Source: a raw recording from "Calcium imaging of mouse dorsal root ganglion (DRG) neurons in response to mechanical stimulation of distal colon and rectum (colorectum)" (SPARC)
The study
The authors record calcium signals in mouse dorsal root ganglion (DRG) neurons while stimulating the attached distal colon and rectum mechanically (distension, mucosal shear) and then chemically (acidic hypertonic solution, inflammatory soup), to characterise colorectal afferents and map their locations across thoracolumbar and lumbosacral ganglia.

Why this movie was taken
It is one of many recordings in a survey of ganglia and stimuli, not chosen for what it shows. It films a live ex vivo T12 DRG, still connected to the colorectum, from a 15.5-week female mouse (saline group). VGLUT2 sensory neurons express GCaMP6f (brighter when calcium rises); widefield. The file name indicates mucosal shear, fluid flow along the colorectal lining; onset times are not recorded. Only a small share of the neurons serve the colon. Top: fluorescence as deposited, reduced in size. Bottom: same field, aligned, each spot's rise over baseline relative to its surroundings (black none, white 6%), lightly smoothed. It hides field-wide changes, and focus shifts, movement or debris can light it up; rings or crescents are probably dust. 175 frames span 0 to 34.8 s, one in 12 kept, so brief events can be missed. Scale not recorded.

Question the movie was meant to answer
Does calcium change in any neurons of this ganglion during mucosal shear, and if so where and when?

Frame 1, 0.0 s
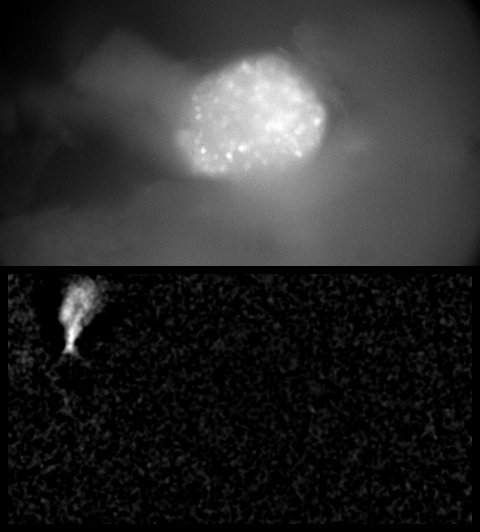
This ganglion holds the cell bodies of sensory neurons, each with one axon that splits toward the periphery and the spinal cord. A T12 ganglion serves mostly skin, muscle and other viscera, and tracing from the mouse distal colon labels only a few scattered neurons at T10 to T12 (PMC11263295). Shear along the mucosa would deform those neurons' endings, probably opening mechanically gated channels. Spikes travelling up the axon can invade the soma and open voltage-gated calcium channels, and GCaMP6f then brightens, rising within a fraction of a second and, in DRG somata, usually returning to baseline within 1 to 2 s (PMC6513768). The experiment asks whether any somata do this during flow.

At this moment the ganglion appears almost entirely quiet. Many rounded somata stand out in the raw image, a few very bright along the margin, but resting brightness reflects indicator level, resting calcium and depth as much as activity. One speck just inside the margin, between two of the bright somata, already stands slightly above the noise, so one neuron may enter the recording with its calcium raised. The one strong signal, a broad flame-shaped patch, lies outside the ganglion, along the edge of the dim neighbouring tissue. It is far larger than a soma and sits where no cell bodies are visible, so it is probably shifting tissue or drifting material rather than neuronal calcium. Whether shear has begun is unknown.

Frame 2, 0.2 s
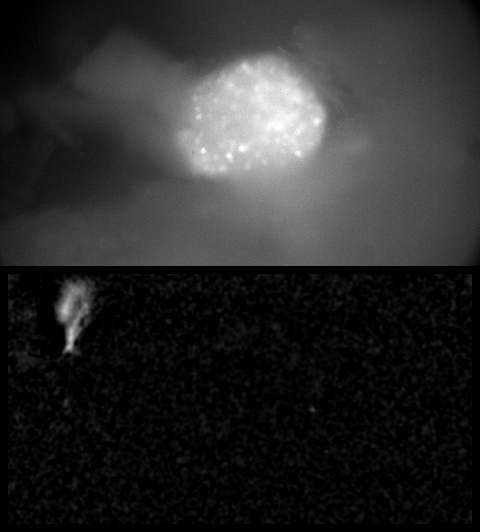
The ganglion stays almost entirely quiet, with one possible exception. A faint speck, about the size of a soma or smaller, stands above the noise just inside the ganglion's margin, between two of the bright resting somata. It is in the same place as the speck at 0.0 s and is only a little clearer now, so its calcium, if that is what it reports, was already raised when recording began and its onset was not caught. Two dim frames cannot yet separate a calcium rise from a slight shift at the edge of a bright cell. A neuron that keeps firing should brighten further or hold its signal over the next frames.

Outside the ganglion, the flame-shaped patch has dimmed, shifted slightly and opened into two strands that meet at the same narrow base. Changing outline while staying anchored at one end fits loose tissue or a strand swaying in the bath, which strengthens the earlier reading that it is not neuronal calcium. Nothing here shows whether shear has begun.

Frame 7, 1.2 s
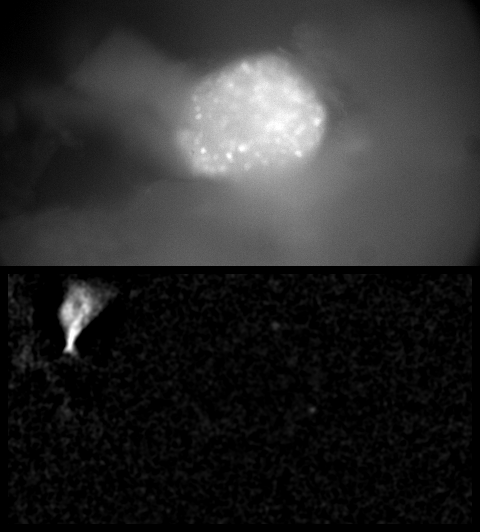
One soma-sized spot near the ganglion's margin may be holding a small, steady calcium rise, and a second may be starting. The speck seen at 0.2 s remains in the same place through 1.2 s, so random noise is now unlikely. It neither climbs nor fades as a brief burst should. Slow, continuing firing could hold calcium at such a plateau, but so could a slight, lasting displacement or focus change at the edge of a bright cell, and the frames do not decide between them.

At 1.2 s a fainter, slightly broader spot stands out just inside the opposite margin, with at most a hint 0.2 s earlier. It could be another neuron whose soma spikes have begun to invade, but it needs to persist or grow. The rest of the ganglion shows no local rise.

Outside, the flame-shaped patch brightens at its fixed base and fans gradually toward the ganglion, still consistent with swaying tissue. That motion does not date the shear.

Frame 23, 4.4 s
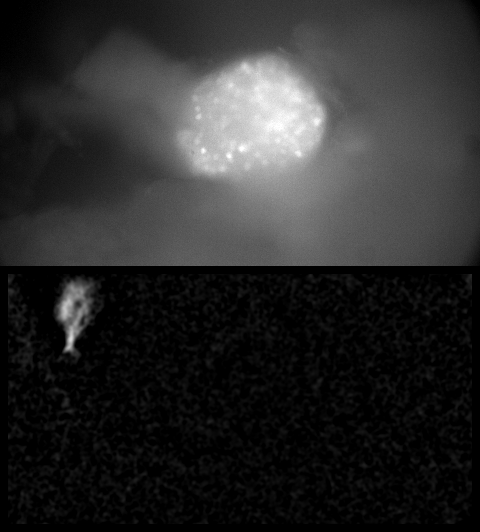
Both candidate neurons return to baseline, and no other soma replaces them. The broader spot brightens a little more to 1.4 s, is faint by 1.8 s and is lost in the noise by 2.2 s. A rise over a few tenths of a second and a fall within about a second is the course expected if a few spikes invaded a soma and calcium was then cleared by pumps and buffers. The first, smaller spot stays in place but weakens through 2.8 s and sinks into the noise by about 3.8 s. That slow reversal makes the lasting displacement I considered earlier less likely. Sparse firing that stopped would fit, but so would a temporary focus change, since both rises are under about 3%. Neither can be tied to shear.

Outside the ganglion, the anchored patch narrows and dims by 4.4 s, and a faint line along the nearby tissue border appears most clearly at 3.4 to 3.8 s, then fades. Edges lighting up together support tissue movement there. By 4.4 s the ganglion shows no detectable local calcium rise.

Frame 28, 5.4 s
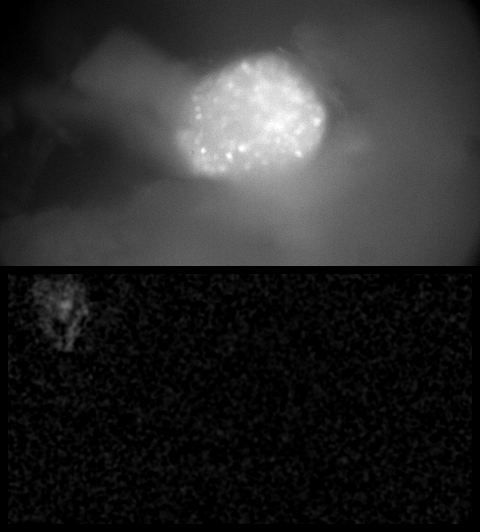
The ganglion's neurons stay at baseline throughout this second. No soma-sized spot rises above the noise from 4.4 to 5.4 s, and neither earlier candidate returns. If shear is already under way, it is not driving a detectable soma response here, though a very brief or weak transient could be missed.

The tissue outside the ganglion moves abruptly instead. Its anchored patch changes only slightly until 5.0 s, begins to dim by 5.2 s, and by 5.4 s has lost most of its signal and spread away from the ganglion into faint strands. A collapse and sideways spread within about 0.2 s fits loose tissue being displaced or tilting out of focus better than calcium being cleared from a cell, which would dim in place. A change in bath flow or a tug on the attached preparation could cause it, but that is a guess. No somata light up with the movement, so it neither visibly excites these neurons nor dates the shear.

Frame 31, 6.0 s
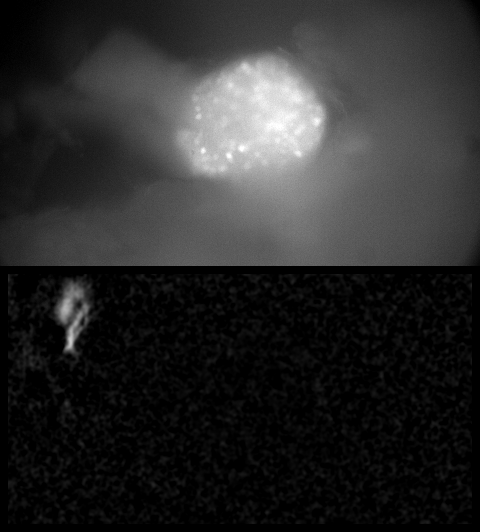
The ganglion's neurons remain at baseline from 5.4 to 6.0 s: no soma-sized spot rises above the noise, and neither early candidate returns. Any colonic afferents with somata in view are either not being driven or are firing too little to register at this sensitivity.

The movement outside the ganglion reverses. The anchored patch fades a little further by 5.6 s, then regains its narrow base and forked strands by 5.8 s and brightens again by 6.0 s. Returning to almost the same shape within about 0.4 s fits a tethered strand or fold swinging back, and argues against the drifting debris I allowed at first. A fluid plume bending light from a fixed point is another possibility. Faint haze also appears along nearby dim tissue at 5.8 to 6.0 s, probably part of the same disturbance. No somata respond during this recoil either, and it does not reveal when shear began.

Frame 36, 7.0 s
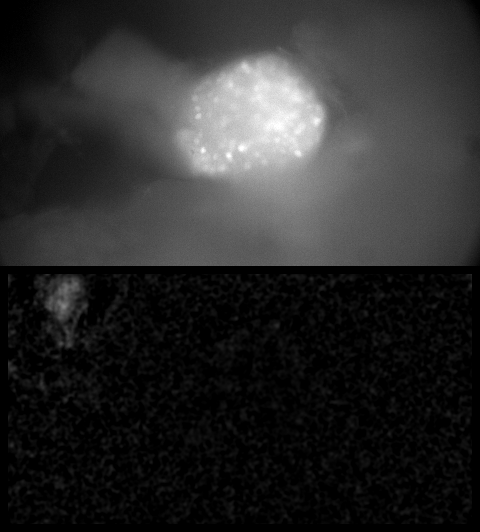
One neuron just inside the ganglion's margin, on the side facing away from the brightest row of resting somata, probably has a brief, weak calcium rise. A soma-sized spot is faint at 6.6 s, clearest at 6.8 s and already fading at 7.0 s. It lies exactly where the broader candidate stood at 1.2 to 1.8 s, so the same cell is probably firing again, and such a quick rise and fall could follow a few spikes invading its soma. Movement remains a real alternative this time. The ganglion shifts by a small fraction of a soma's width from about 6.2 s, and faint haze appears inside the same margin. The ganglion keeps its new position while the spot fades, however, which favours calcium. The other neurons show no local rise.

The anchored patch outside holds its shape to 6.4 s, then dims and loses its narrow base by 7.0 s while its far end spreads. This second loss comes more gradually than that at 5.4 s, and fits repeated sway or a fluctuating plume. Nothing here dates the shear.

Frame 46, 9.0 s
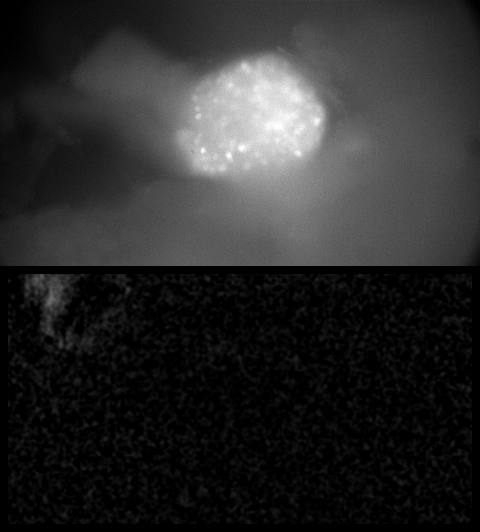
One neuron inside the ganglion, near the row of bright resting somata, produces the sharpest candidate calcium transient so far. Its soma is near baseline at 7.4 s, stands out as a compact spot at 7.6 s, about 3% above the adjoining tissue in the raw image, is dimmer in the same place at 8.0 s, still faint at 8.4 s and lost in the noise by about 8.8 s. A rise within about 0.2 s followed by a decline over about a second is what GCaMP6f should report when one or a few spikes open the soma's calcium channels and pumps and buffers then clear the calcium. Neighbouring somata do not light up with it, which argues against ganglion movement, though a small local focus change remains possible. A single brief event could be a shear-driven colonic afferent or spontaneous firing, and without an onset time I cannot choose.

Outside, the anchored patch keeps changing outline and the nearby tissue border brightens faintly from 8.0 s, consistent with continuing sway. No soma shows a rise at 9.0 s.

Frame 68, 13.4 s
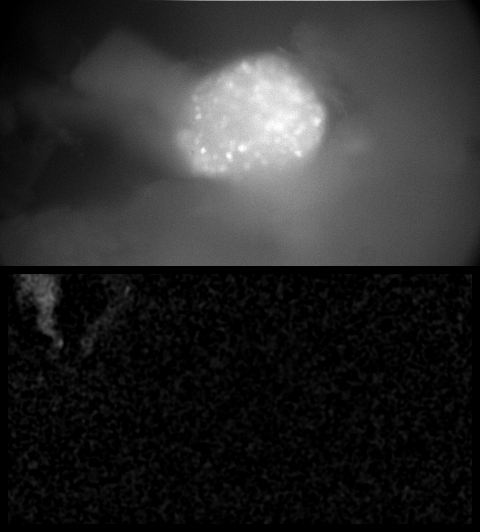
One neuron just inside the ganglion's margin, on the side away from the bright row of somata, probably fires twice in quick succession. A compact, soma-sized spot rises at 10.0 s, is clearest at 10.2 s and has almost gone by 10.6 s. It returns more strongly at 11.0 s, peaks at about 11.2 s and declines until it is lost in the noise by about 12.2 s. A rise over a few tenths of a second and a slower fall fits a few spikes invading the soma, followed by clearance. It is the same spot that brightened at 1.2 to 1.8 s and at 6.8 s, so one cell is firing sporadically, at irregular intervals of about one to five seconds. The 7.6 s neuron does not respond again.

Outside, the patch and the nearby tissue border sharpen into two limbs by 11.2 s, blur at 12.0 s and sharpen again by 12.6 to 13.4 s. The spot does not return with the second sharpening, and the ganglion itself hardly moves during either rise, which weakens movement as the cause. Irregular firing of this kind could be spontaneous or driven, and nothing links it to shear.

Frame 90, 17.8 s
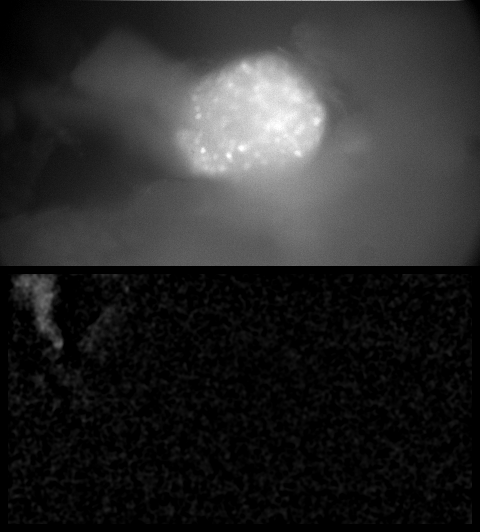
The ganglion's neurons stay close to baseline from 13.4 to 17.8 s. A few faint specks rise just over the noise for under a second between about 15 and 17.5 s, one well inside the ganglion, but none reaches the strength of the earlier candidates. Neither the 7.6 s neuron nor the neuron that fired at 6.8, 10.2 and 11.2 s responds again. Firing strong enough to register should raise GCaMP6f for a second or so, so a strong response in any visible soma is unlikely. If shear is under way, either few colonic afferents lie in view or their firing is too brief or sparse to detect. The faint specks coincide with a slow creep of the ganglion by a small fraction of a soma's width, so movement could account for them.

Outside, the anchored patch breaks into loops near its base at 14.8 s, then regains its narrow base by 15.6 s and largely keeps it through 17.8 s. The second limb follows the border of the dim tissue strip, supporting movement there. The disturbance does not date the shear.

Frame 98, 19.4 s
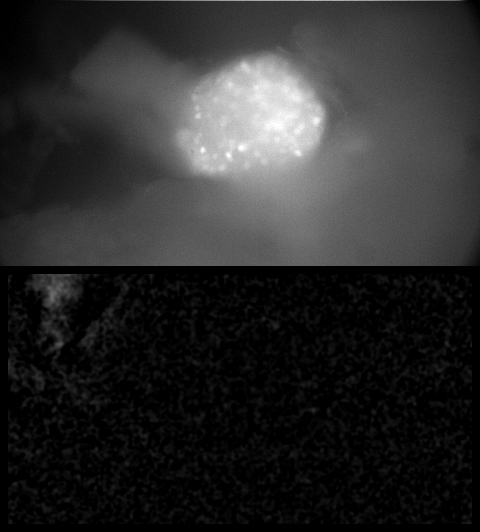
Two neurons may be starting weak calcium rises at the end of this interval, after a ganglion at baseline from 17.8 s to about 19 s. At 19.2 to 19.4 s two faint specks lie near the ganglion's margin, and both are at familiar places. One is where the neuron that began the recording with raised calcium stood. The other, away from the bright row of somata, is where the sporadically firing neuron brightened at 1.4, 6.8, 10.2 and 11.2 s. Return to the same spots makes spikes invading those two somata more plausible than noise. The ganglion's slow creep reaches its greatest extent at about 19 s, however, so a shift at the margin is a real alternative, and both specks are weak. The 7.6 s neuron remains silent, so its transient still looks isolated rather than part of a repeating or sustained response.

Outside, the anchored patch keeps its narrow base through 18.8 s. It then breaks open and dims near the base by 19.4 s, while its far end broadens toward the ganglion. A swaying strand or fluctuating plume still fits. This disturbance gives no shear onset.

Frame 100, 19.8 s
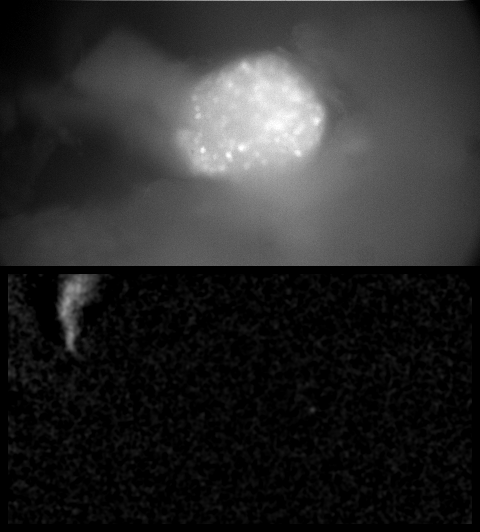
One neuron near the ganglion's margin, beyond one end of the row of bright resting somata, may be starting a calcium rise. One of the two faint specks noted at 19.4 s stays in place at 19.6 s and stands out as a compact spot by 19.8 s, so that speck now looks less like noise. Calcium building over about 0.4 s would fit several spikes invading the soma in succession, with GCaMP6f summing their calcium entry faster than pumps remove it. The rise is still weak, and a slight shift at the margin could mimic it; the next frames should show whether it holds or decays. The other speck is lost by 19.8 s, and the 7.6 s neuron stays silent.

Outside, the anchored patch regains its narrow base by 19.6 s and sharpens by 19.8 s as the border limb fades. This coincides with the spot's brightening, so disturbance remains an alternative, although the neighbouring somata show no matching change. Shear timing stays unknown.

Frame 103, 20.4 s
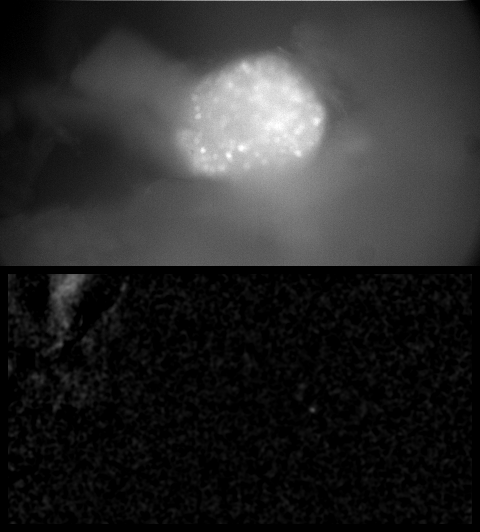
The neuron near the ganglion's margin, beyond the end of the bright row, goes on raising its calcium. Its compact spot stays in the same place and strengthens from 19.8 s to a peak at 20.2 to 20.4 s. A single brief burst should already be decaying a second after it began, so the continued climb would fit further spikes invading the soma, with calcium entry still outpacing removal. A displacement at the margin is now less likely, because the ganglion is already drifting back and the tissue around the spot darkens while the spot itself brightens. Slightly deeper in the ganglion, a fainter, broader patch appears at 20.0 to 20.2 s and is a little weaker by 20.4 s. It could be an out-of-focus neighbouring soma or local tissue movement.

Outside, the anchored patch dims and breaks at its base by 20.4 s while the border limb returns. The marginal spot keeps strengthening through this change, which weakens the shared disturbance I suspected at 19.8 s. Sustained firing would suit a continuing stimulus, but spontaneous activity fits equally well without a shear onset.

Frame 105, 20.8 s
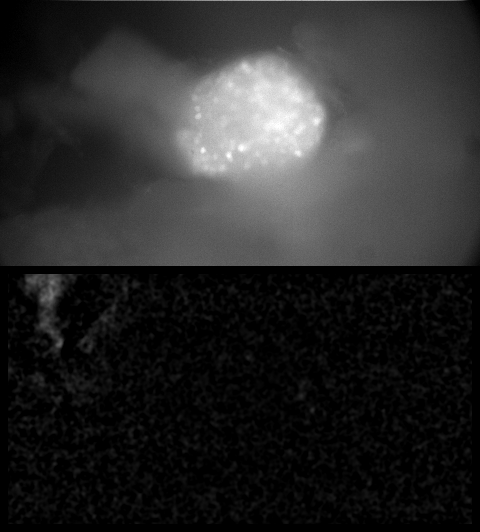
The neuron near the ganglion's margin, beyond the end of the bright row, is losing part of its calcium rise. Its spot drops at 20.6 s and is down by nearly half at 20.8 s, staying in one place and still above the noise. That fits less frequent spikes invading the soma, so pumps and buffers gain on calcium entry. The build-up from about 19 s, the peak at 20.2 to 20.4 s and the start of a decay resemble a short train of spikes better than a lasting displacement, though a temporary focus change could still mimic so weak a signal. Well inside the ganglion a second soma may have a brief, fainter rise, as a compact spot at 20.6 to 20.8 s. The broader patch between margin and centre is still visible at 20.8 s. Because it does not fade with the marginal spot, it is probably a separate source, either an out-of-focus soma or local movement.

Outside, the anchored patch regains its base and swings away from the ganglion, while the border limb persists. The decline does not reveal whether shear drove the firing.

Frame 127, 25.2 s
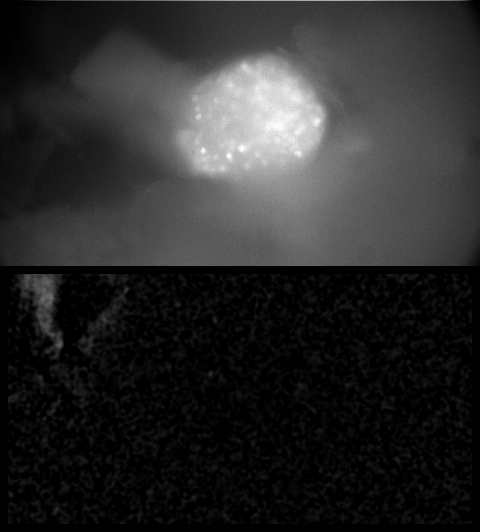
Two sources in the ganglion keep their calcium raised for longer than a single burst would allow. The marginal neuron holds a reduced rise, at about half its peak, to 22.0 s, then falls into the noise apart from a weak flicker at about 23.6 s, so sparse firing probably continued after the 20.4 s peak. The fainter, broader patch slightly deeper, first noted at 20.0 s, stays in the same place. It is weak at 21.6 s, clearer at 22.2 s, weak again to 23.8 s, clearer at 24.4 s and close to the noise by 25.2 s. Repeated or irregular spiking in an out-of-focus soma would fit. Its blurred outline and low signal also allow slow movement, and the ganglion is drifting back toward its starting position during these same seconds, so I trust this source less than the compact ones.

Outside, the anchored patch keeps its narrow base and the border limb persists throughout, so neither tracks these changes. On the side of the dim tissue strip, a few cell widths in from the margin, a faint compact speck is barely visible at about 24 s and reappears at 25.0 to 25.2 s. None of these rises can be assigned to shear.

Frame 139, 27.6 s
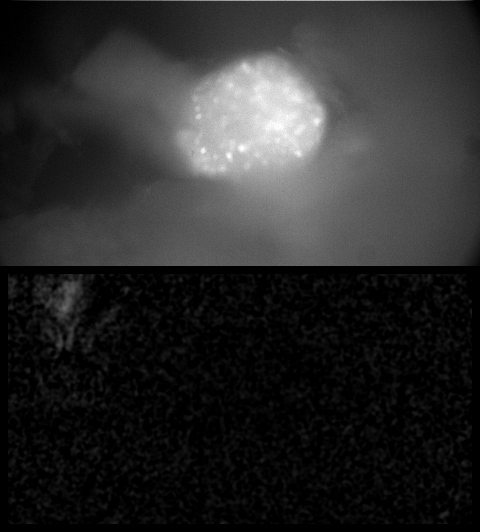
One neuron on the side of the dim tissue strip, a few cell widths in from the ganglion's margin, probably has a brief calcium rise. The faint speck of 25.2 s is a compact soma-sized spot in the same place and brightest at 25.6 to 25.8 s, fainter at 26.0 s and lost in the noise by 26.4 s. A few spikes invading the soma, then clearance by pumps and buffers, would fit a course of about a second, although so weak a signal could also be a small focus change. Across the ganglion, the marginal neuron beyond the bright row brightens weakly again at 25.4 to 25.8 s. The two rises overlap, but both are faint, and two neurons that fire now and then will sometimes coincide. The deeper, broader patch does not strengthen again.

Outside, the anchored patch briefly softens at 26.0 s and recovers, then by 27.6 s swings toward the ganglion and splits near its base. No soma brightens with that larger disturbance, so movement there does not automatically create neuronal spots. These events still cannot be assigned to shear.

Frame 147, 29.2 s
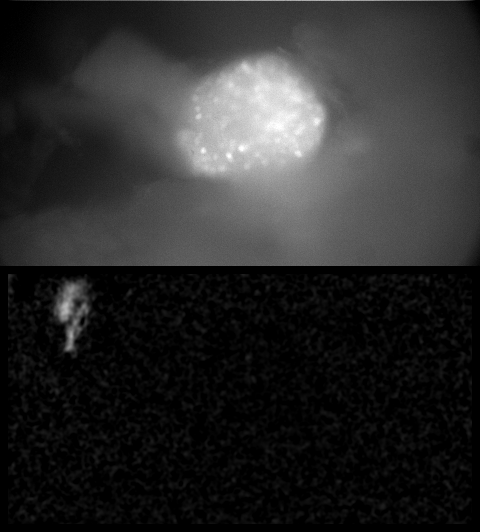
One neuron well inside the ganglion may be starting a calcium rise. Its compact spot emerges from the noise at 28.6 to 28.8 s and holds faintly in the same place to 29.2 s. It is where a brief spot appeared at 20.6 to 20.8 s, which makes the same soma firing again more plausible than noise. Calcium that rises and stays up for several tenths of a second would fit repeated spikes invading the soma, but the signal is weak and a local focus change could mimic it. The neuron on the side of the dim tissue strip, the marginal neuron and the 7.6 s neuron do not fire detectably.

Outside, the anchored patch is still split at its base at 27.8 s, rejoins into one narrow stalk by 28.2 s as the faint limb beside it fades, then gathers its spread far end and brightens to 29.2 s. Re-forming at the same attachment point fits a tethered strand settling back or a plume steadying, rather than cellular calcium. The inner spot rises during this recovery, so a shared disturbance is possible, although the other somata do not change with it. Nothing here reveals when shear began.

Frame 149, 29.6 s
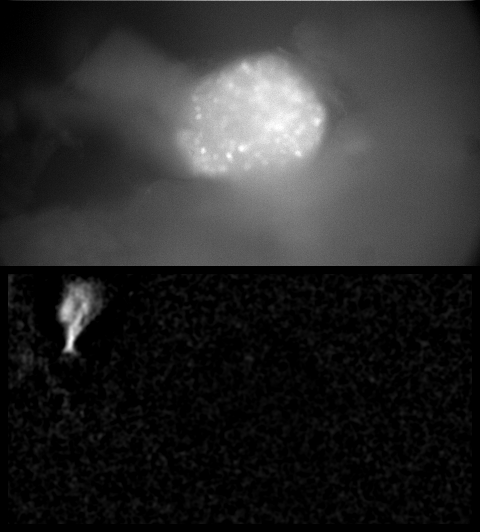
The inner neuron holds its weak calcium rise from 29.2 to 29.6 s, while the ganglion's other neurons remain at baseline. Its spot stays compact, in one place and at nearly the same strength. GCaMP6f should already be falling in a soma that had fired only one brief burst, so a slow train of spikes would fit, with calcium entry roughly balancing removal. No other candidate fires detectably again, though single spikes could be missed.

Outside the ganglion, the tethered strand or plume continues the recovery that began after 28.2 s. Its narrow base brightens steadily through 29.4 s and is sharpest at 29.6 s, while its far end widens toward the ganglion. A faint haze also emerges in the dim tissue beyond the base, which suggests that the disturbance reaches past the strand itself. A change in bath flow or a slight pull on the tissue could do this, but that is a guess. The patch brightens strongly while the inner spot stays level, so the two are not simply linked, and neither gives a shear onset.

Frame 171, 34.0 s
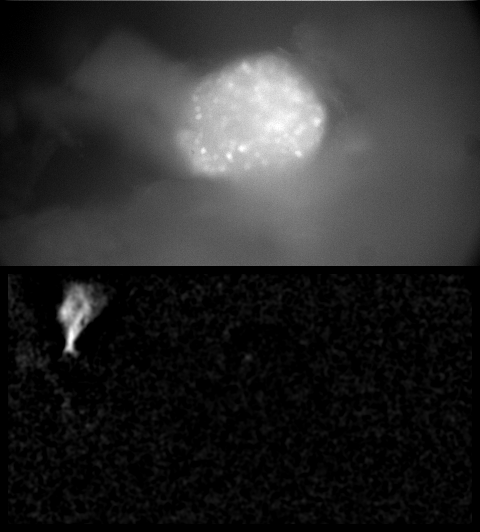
Two neurons hold raised calcium together for about three seconds. The inner soma, already faintly raised since 28.8 s, dips at about 30.4 s, then steps up to its highest level by 31.2 to 31.4 s and stays near it through 34.0 s. The marginal soma, just beyond the end of the bright row, leaves baseline at about 30.4 s, climbs to a peak at about 32.0 s, weakens by 33.2 s and is gone by 33.8 s. Both outlive a single brief burst, so repeated spikes probably keep calcium entering, and the different starts and endings suggest separate firing. The marginal spot is in the same place as the rises at the start of the recording and at 19.4 to 22.0 s, so it is probably the same neuron in a third episode.

The inner step follows the marginal onset by about half a second, and this pair also rose close together near 20.5 s. That could mean a shared drive such as shear, coincident spontaneous firing, or a small focus shift acting on both. The ganglion hardly moves during these seconds and the neighbouring somata stay at baseline, which argues against the last. No stimulus onset is known.

Outside, the anchored patch keeps its stalk and only its far end fluctuates, without tracking either spot.

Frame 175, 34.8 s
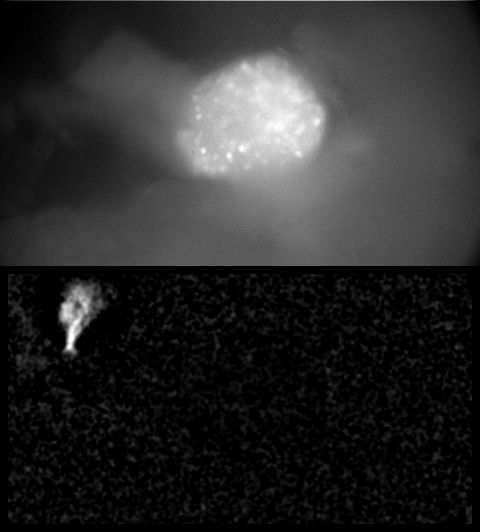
The inner neuron's calcium rise lasts to the end of the recording. Its soma stands out at 34.2 and 34.4 s and is harder to see at 34.6 and 34.8 s, mainly because the noise is stronger across the whole map at the end. In the raw fluorescence it has slipped only slightly and is still clearly above its resting level. Firing has probably gone on, and when this rise ends is not recorded. The marginal neuron that rose with it stays at baseline.

Outside, the anchored patch keeps its stalk and nearly the same shape, so the inner soma is not following movement there.

Over the recording, a few compact somata show weak calcium rises. One fires repeatedly and briefly, one rises once at 7.6 s, and the marginal and inner neurons hold rises for seconds, but no strong or widespread response appears. That fits sparse colonic input to T12, though spontaneous firing or small focus changes remain possible, and without a shear onset none can be assigned to the stimulus.

